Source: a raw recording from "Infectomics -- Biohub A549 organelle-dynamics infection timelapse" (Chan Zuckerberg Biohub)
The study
Live A549 human lung adenocarcinoma cells carrying fluorescent organelle reporters are filmed in 3D by combined label-free and light-sheet microscopy, with or without flavivirus. For this marker there are two conditions, six fields each: uninfected (well C1) and Zika virus at MOI 5 (well C2).

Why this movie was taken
It is one Zika field (well C2) of a systematic collection, not chosen for what it shows. Top panel: green, G3BP1, a cytosolic protein that gathers in stress granules; magenta, an mCherry viral infection sensor. From general knowledge, not the record, such sensors are anchored in the endoplasmic reticulum and move into the nucleus once cut by the viral protease. Bottom panel: label-free phase of the same field, one plane. 66 frames, 30 min apart, 3.5 to 36 h after infection (taking the archive's 'hours post perturbation' as the first frame); 0.186 µm per pixel. Frames 44-45 are empty (black). Fluorescence is a projection that may not span the cells' depth, at gamma 0.7 and fixed contrast; bright parts can saturate. Bleaching, drift and focus are uncorrected. Fields of one well may overlap.

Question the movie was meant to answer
Do sensor signal, G3BP1 distribution and cell shape change over time after adding Zika virus, and if so when and in which cells?

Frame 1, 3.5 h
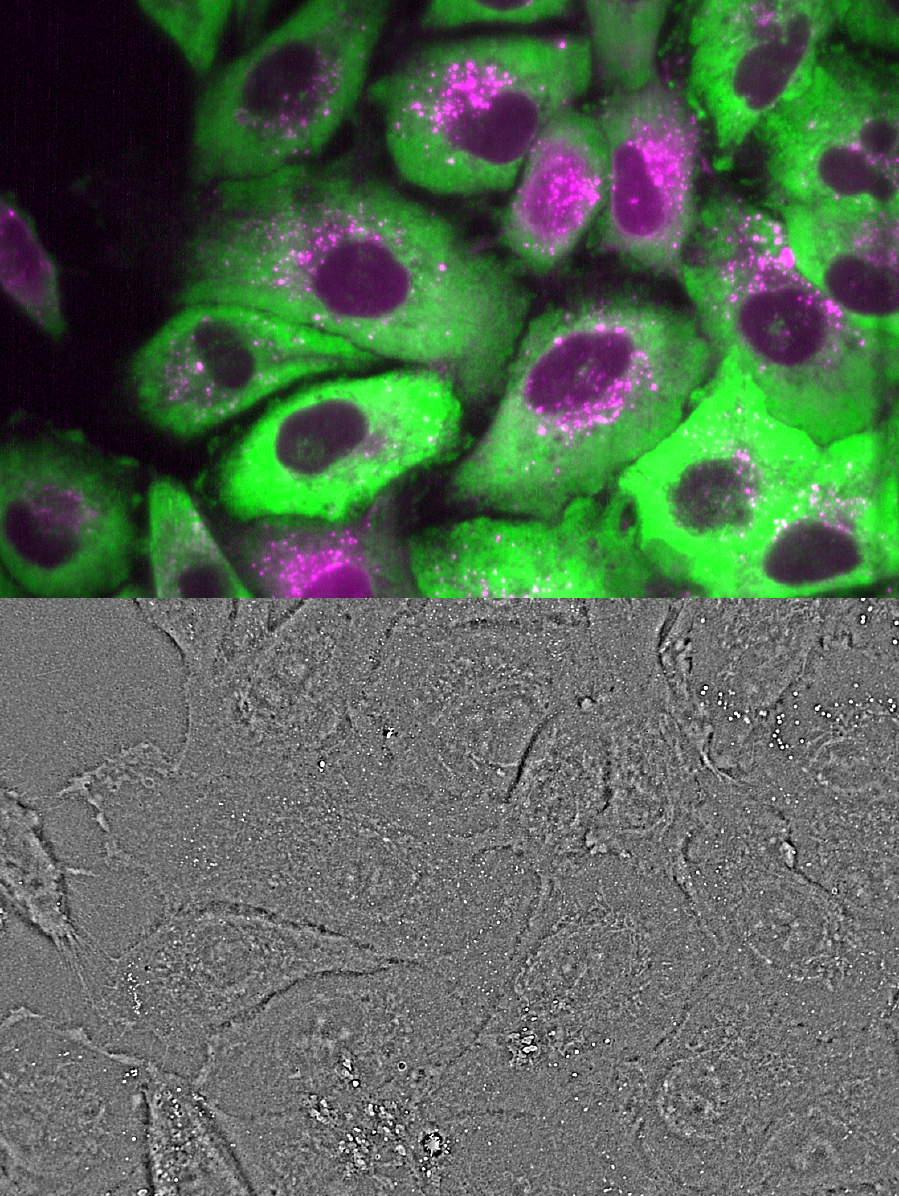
These are A549 lung epithelial cells, spread and mostly touching, a few hours into exposure to Zika virus. Zika is known to enter by endocytosis and have its RNA genome translated at the ER into one polyprotein, which the viral NS2B-NS3 protease and host enzymes cut apart. A sensor of this type should report that protease by releasing mCherry from the ER into the nucleus. G3BP1 reports a second response: when stress stalls translation initiation, it condenses with untranslated mRNA into stress granules, which flaviviruses often suppress.

At 3.5 h the cells look unstressed. G3BP1 fills the cytoplasm smoothly and is excluded from nuclei, with no distinct granules, although its level differs widely between cells. The sensor is concentrated in perinuclear puncta rather than a clear ER network; these are probably lysosomes, where mCherry resists degradation. Most nuclei carry only faint sensor signal, but two small neighbouring cells near the top and one at the lower edge have brighter nuclei. Those cells also have abundant sensor elsewhere and little G3BP1, so high expression or out-of-focus cytoplasmic signal is as likely as early cleavage. Each cell's later nuclear signal must therefore be judged against its own baseline. Phase shows flat, attached cells with intact nuclei and no obvious cytopathic damage.

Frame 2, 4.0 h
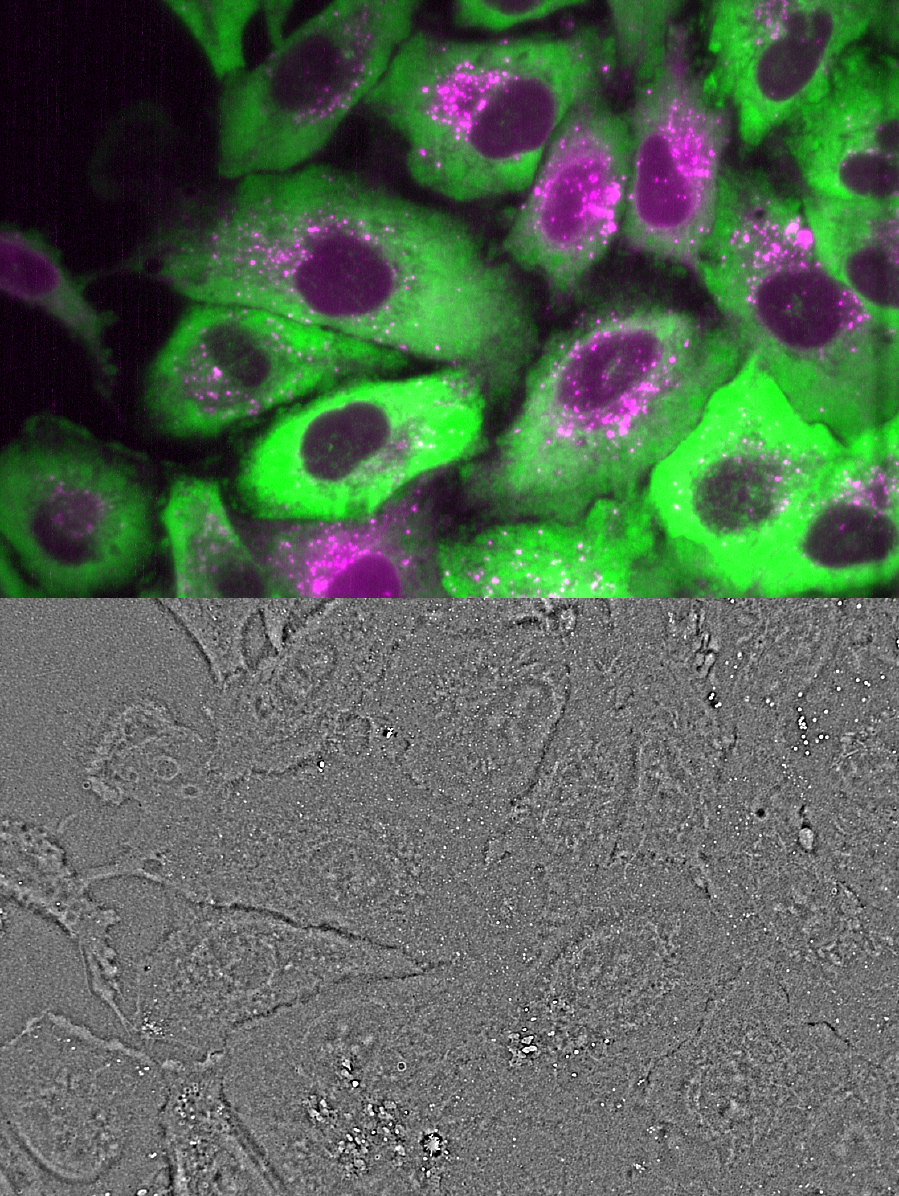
The cells remain in their unstressed state, and the visible activity is ordinary motility and organelle traffic. G3BP1 is still smooth in the cytoplasm and excluded from nuclei, with no stress granules, so nothing here indicates a translation block. The white spots in high-G3BP1 cells coincide with sensor puncta and are therefore better read as overlap than as granules.

The sensor puncta have rearranged around and over the nuclei within 30 min, as expected of mobile lysosomes or related vesicles, though a focal shift could contribute. In the left cell of the small pair, the nucleus now stands out more clearly from the surrounding signal, suggesting that overlying cytoplasm added to its earlier brightness. Neither cell of the pair shows a convincing nuclear gain, so viral cleavage remains undemonstrated.

At the open edge, the spindle-shaped cell has extended a broad protrusion toward its neighbours, and a barely fluorescent cell has spread a ruffled margin into free space, so actin-driven movement is intact.

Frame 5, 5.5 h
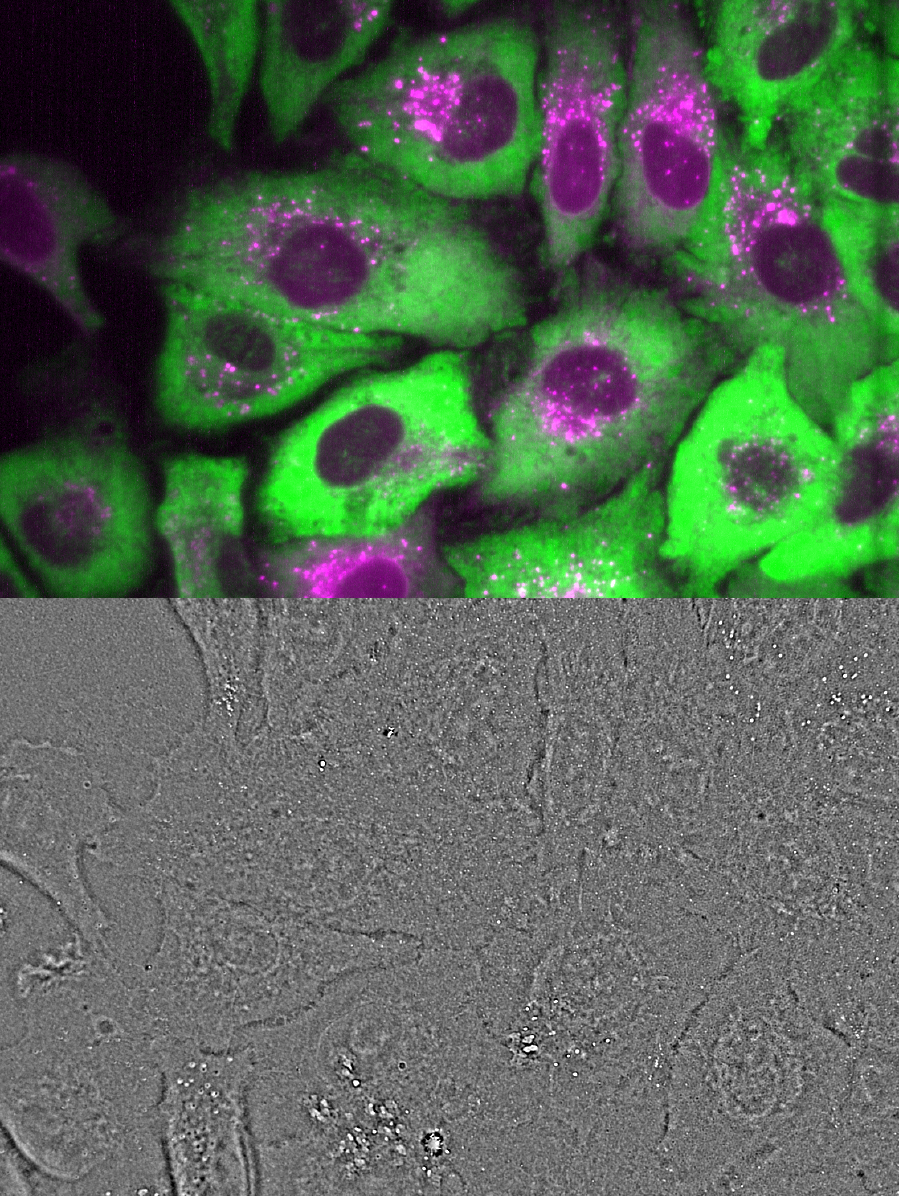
The monolayer is still remodelling without a visible infection response. G3BP1 stays diffuse in the cytoplasm, so no cell has assembled stress granules. This is expected whether or not virus has entered, since flavivirus protease usually accumulates later.

The small pair at the top straightens into slender, parallel cells, and their sensor puncta collect mainly at the upper ends of their nuclei. With fewer puncta overlying them, both nuclei keep a fairly even, moderate sensor signal. Nuclear mCherry is therefore a real part of their baseline, more than the overlying cytoplasm alone, but it does not rise progressively as new cleavage should make it. In the large central cell, puncta shift from a ring to a cluster on one side of the nucleus, probably carried on microtubules toward the centrosome.

At the open edge, the spindle-shaped cell spreads a broad lamella by 5.0 h while keeping a thin trailing process. Such spreading needs working actin and adhesions, so it argues against early cytopathic damage.

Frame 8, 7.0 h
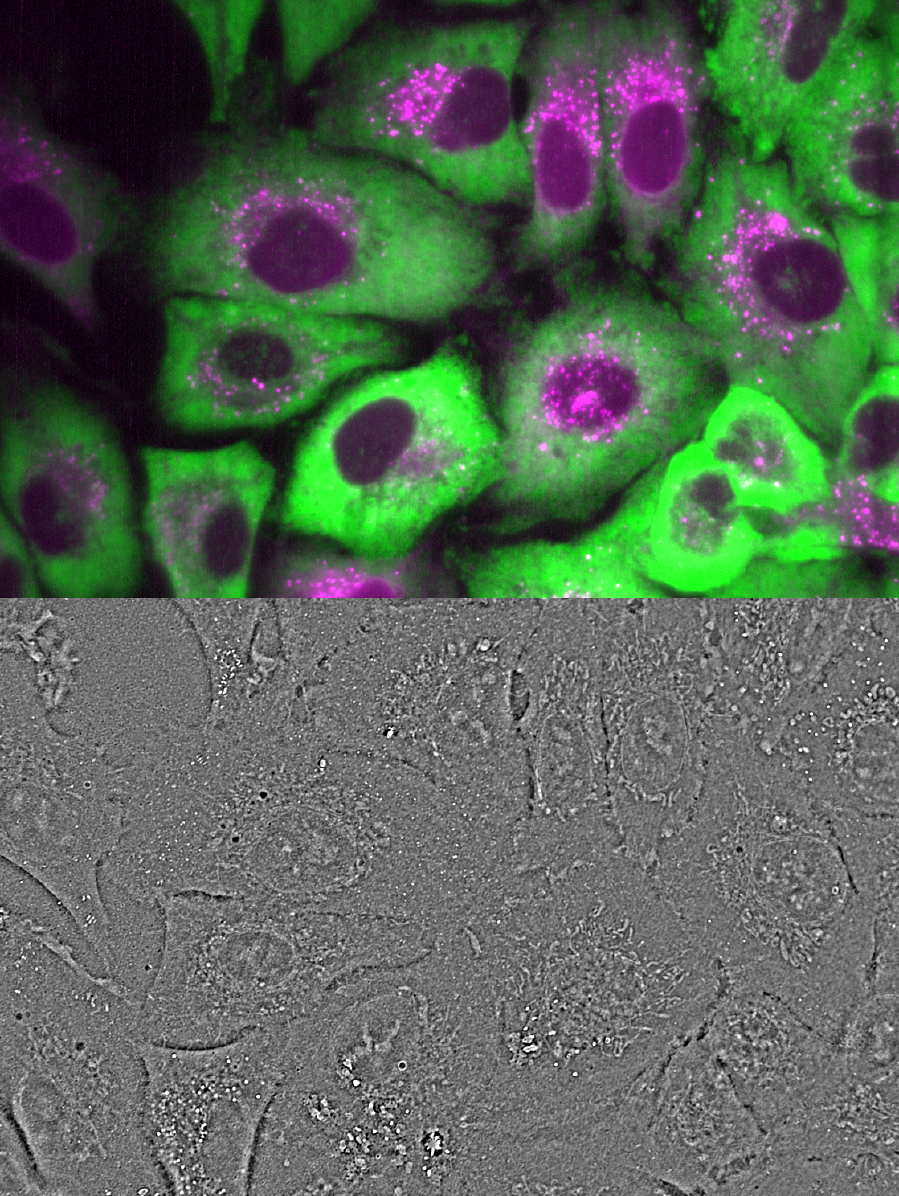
The high-G3BP1 cell near the lower right divides, so its cell-cycle and cytoskeletal machinery still works about 7 h into exposure. By 6.0 h it has rounded up and lost its clear nuclear outline. G3BP1 surrounds a narrow dark band, probably the metaphase chromosome plate, with sensor puncta partitioned on either side. By 6.5 h it has become two compact daughters, and by 7.0 h both have flattened, with G3BP1-poor nuclear regions reappearing as nuclei reform. This rounding is mitotic rather than cytopathic, since the daughters quickly re-attach. It does not show whether the cell is infected.

G3BP1 remains diffuse elsewhere, without stress granules. The small upper pair keeps its moderate nuclear sensor signal, so protease activity is still undemonstrated. In the large central cell, puncta regroup over the nucleus, which could mimic nuclear sensor gain. Mitochondria-like threads and nucleoli look sharper in phase, probably because the focal plane shifted.

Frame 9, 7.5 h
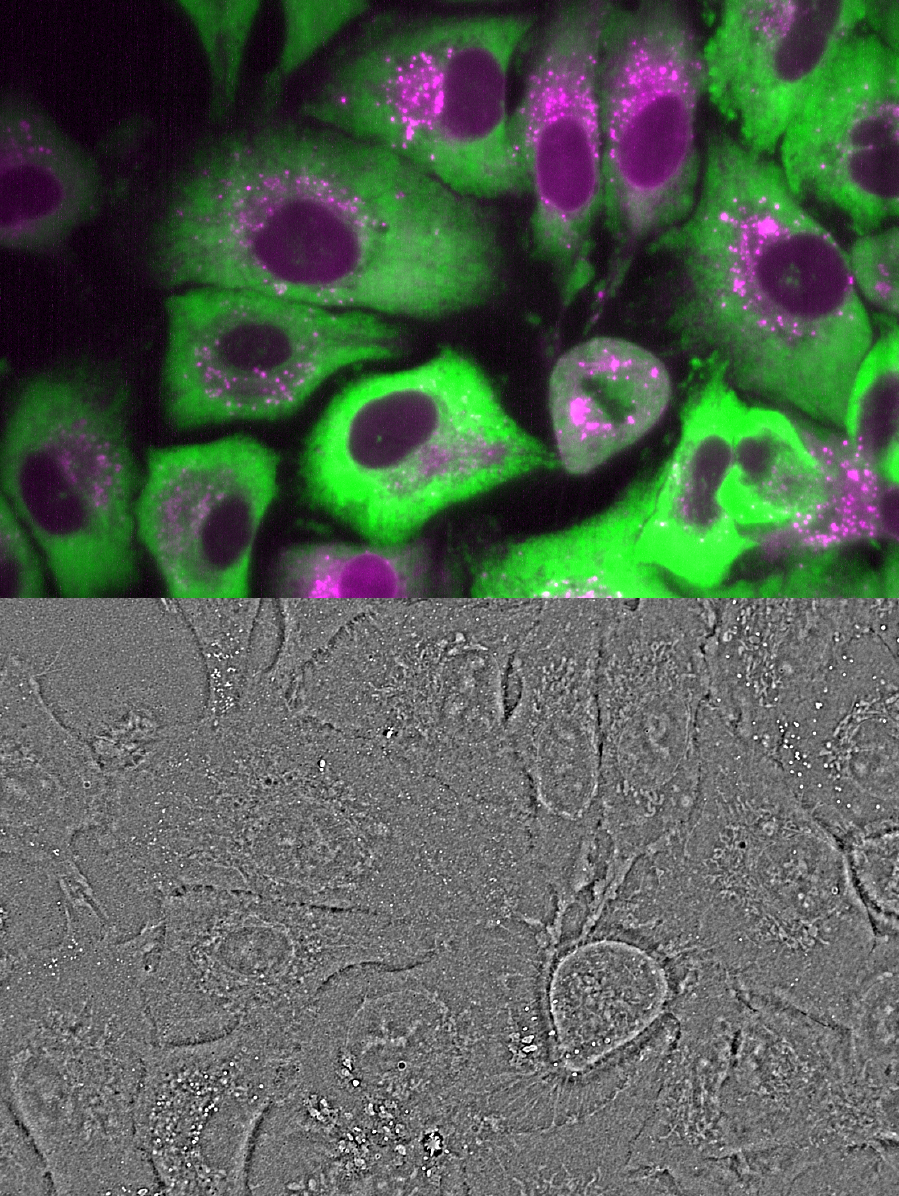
The large central cell enters mitosis, the second cell in this field to do so, so an early cell-cycle block is not general here. Within 30 min it rounds from a broad, flat sheet. Phase shows a sharp contour with fine strands radiating from it, probably retraction fibres that keep it anchored. An oblique G3BP1-poor band, probably the metaphase plate, lies between two groups of sensor puncta. The puncta over its nucleus at 7.0 h may therefore have reflected prophase reorganisation. With the nuclear envelope presumably open, nuclear and cytoplasmic mCherry can mix, so its daughters will need new sensor baselines.

The small upper pair has thin processes reaching into the vacated space, either newly extended or uncovered. The earlier daughters keep spreading, with clearer nuclei. A cell cut off by the right edge also looks rounded, but its cause is unclear. No stress granules or convincing nuclear sensor gain appear in interphase cells.

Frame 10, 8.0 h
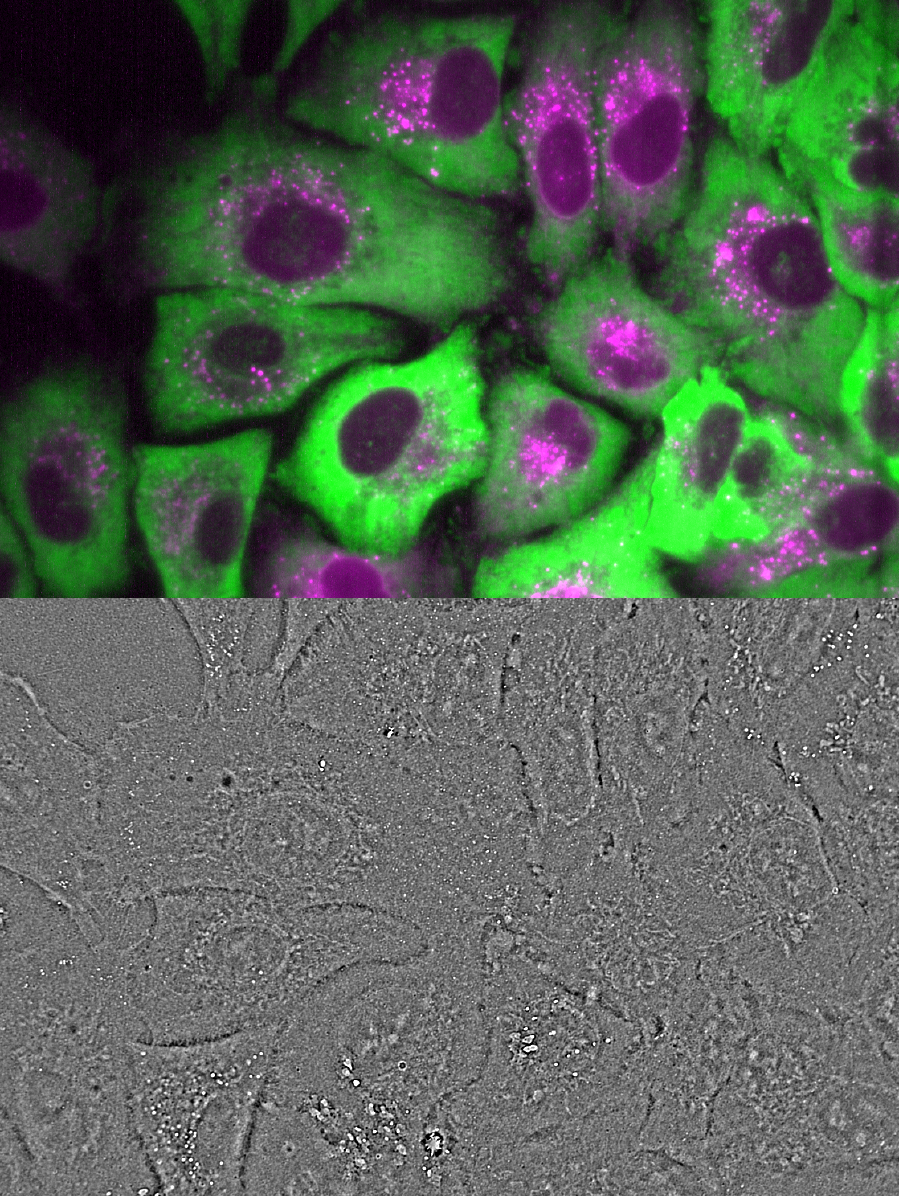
The large central cell completes mitosis: within 30 min it goes from probable metaphase to two re-attached daughters, so its spindle, cytokinesis and adhesion machinery are working. The daughters lie on opposite sides of the former plate and spread into the space their mother vacated. G3BP1-poor nuclei have reappeared, implying that the nuclear envelopes have reformed. Each daughter inherits a group of sensor puncta, clustered on the side of its nucleus away from its sister, as expected if vesicles gathered at the spindle poles stay near each centrosome.

Both new nuclei carry modest sensor signal, about as much as their mother's nucleus held before division. Mitosis therefore added little, and this inherited level is simply their baseline, not evidence of cleavage.

The rounded cell at the right edge has also flattened, with a visible nucleus, so its rounding was probably mitotic rather than cytopathic. G3BP1 remains diffuse, and the upper pair shows no clear nuclear gain.

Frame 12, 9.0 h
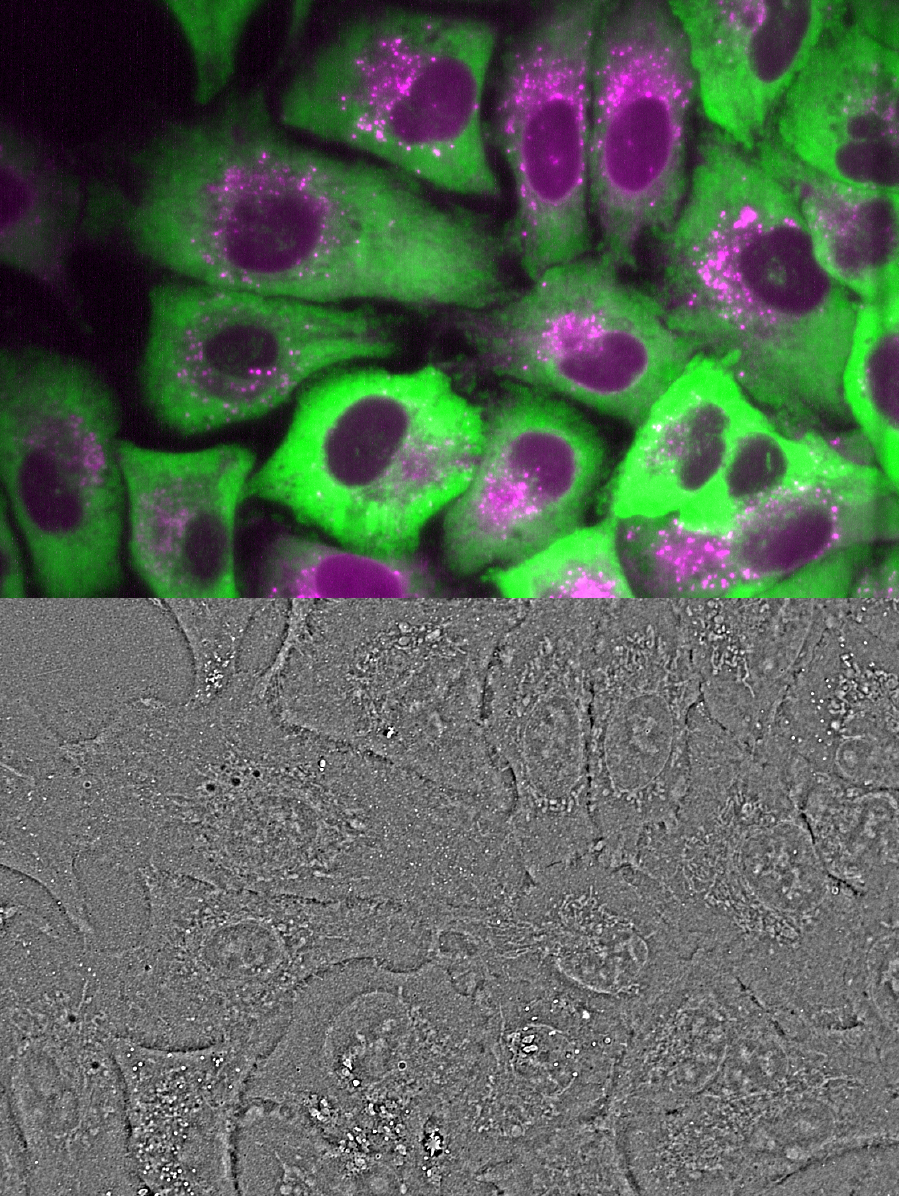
Cell division continues about 9 h into exposure, still without visible stress granules. The high-G3BP1 cell at the lower edge retracts and rounds into a compact body with a sharp phase rim at 8.5 h, then a spread high-G3BP1 cell occupies the site again by 9.0 h. This rapid rounding and recovery is probably another mitosis rather than cytopathic damage, although the field edge hides the plate and any second daughter.

The central daughters are settling into interphase. Their nuclei have become larger, smooth ovals, and their sensor puncta have moved off them into juxtanuclear clusters, as expected of vesicles gathered near the centrosome. Even sensor signal remains in both nuclei, so overlying puncta do not explain all of it, but it stays at their mother's level without rising, so cleavage is not indicated. The upper daughter also extends a thin process into free space.

The small upper pair's nuclei look crisper, but not brighter; phase detail sharpens too, suggesting better focus rather than protease activity.

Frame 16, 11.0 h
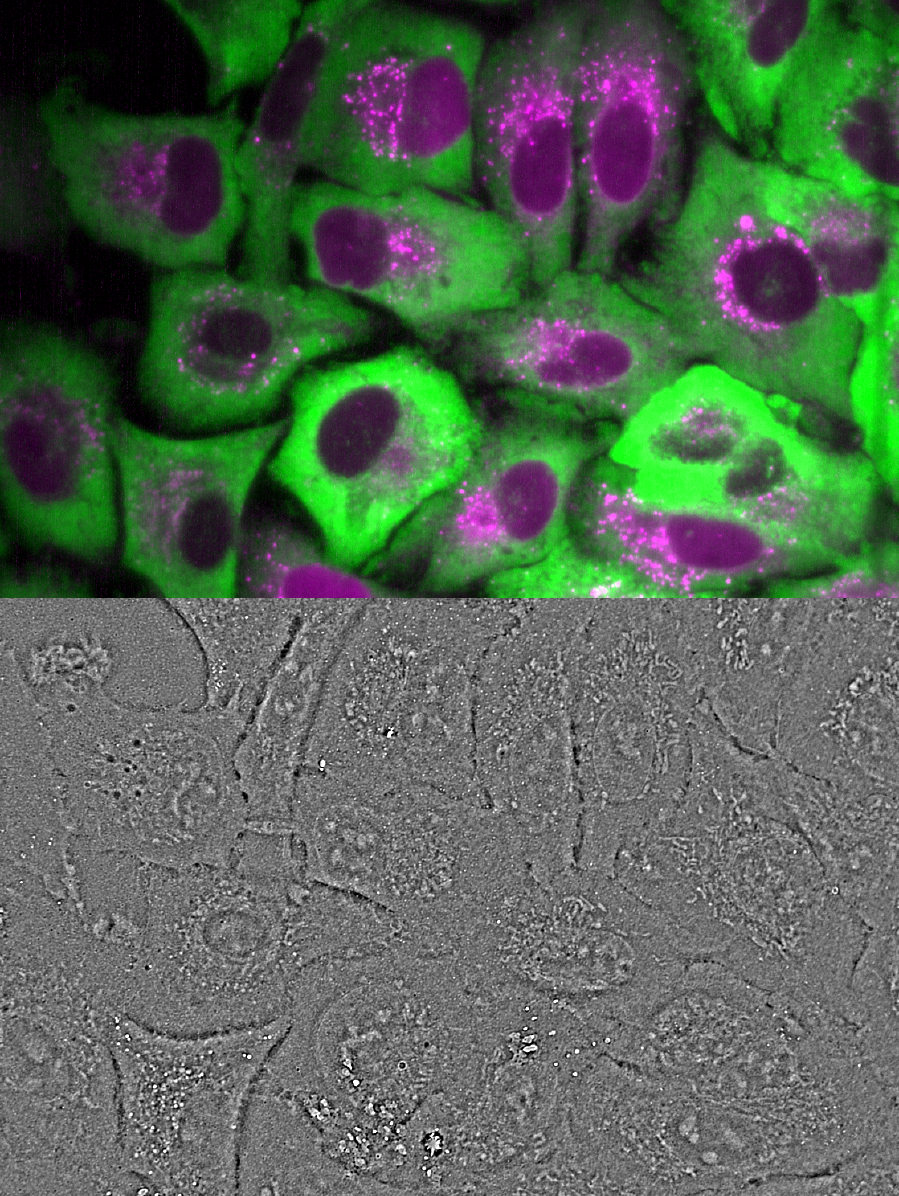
The broad cell near the open edge divides, so mitosis still completes about 11 h into exposure. By 10.0 h it has narrowed to a sharply outlined spindle with no clear nuclear void and its sensor puncta separated. By 10.5 h there are two daughters, and by 11.0 h both have re-spread with distinct nuclei. Their puncta again lie on the sides away from each other, supporting inheritance with the spindle poles. A slender cell moves down from above between the daughters, probably exploiting the space opened by their mother's retraction.

G3BP1 stays diffuse, without stress granules. The small upper pair shows no convincing nuclear sensor gain. Two other nuclei have brightened by roughly 40% since 9.0 h, the one beneath the high-G3BP1 daughters at the lower right and that of the cell left of the pair, making both candidates to follow. The high-G3BP1 daughters have shifted off the first and it has changed shape, however, so altered overlap or nuclear thickness could explain this without viral cleavage.

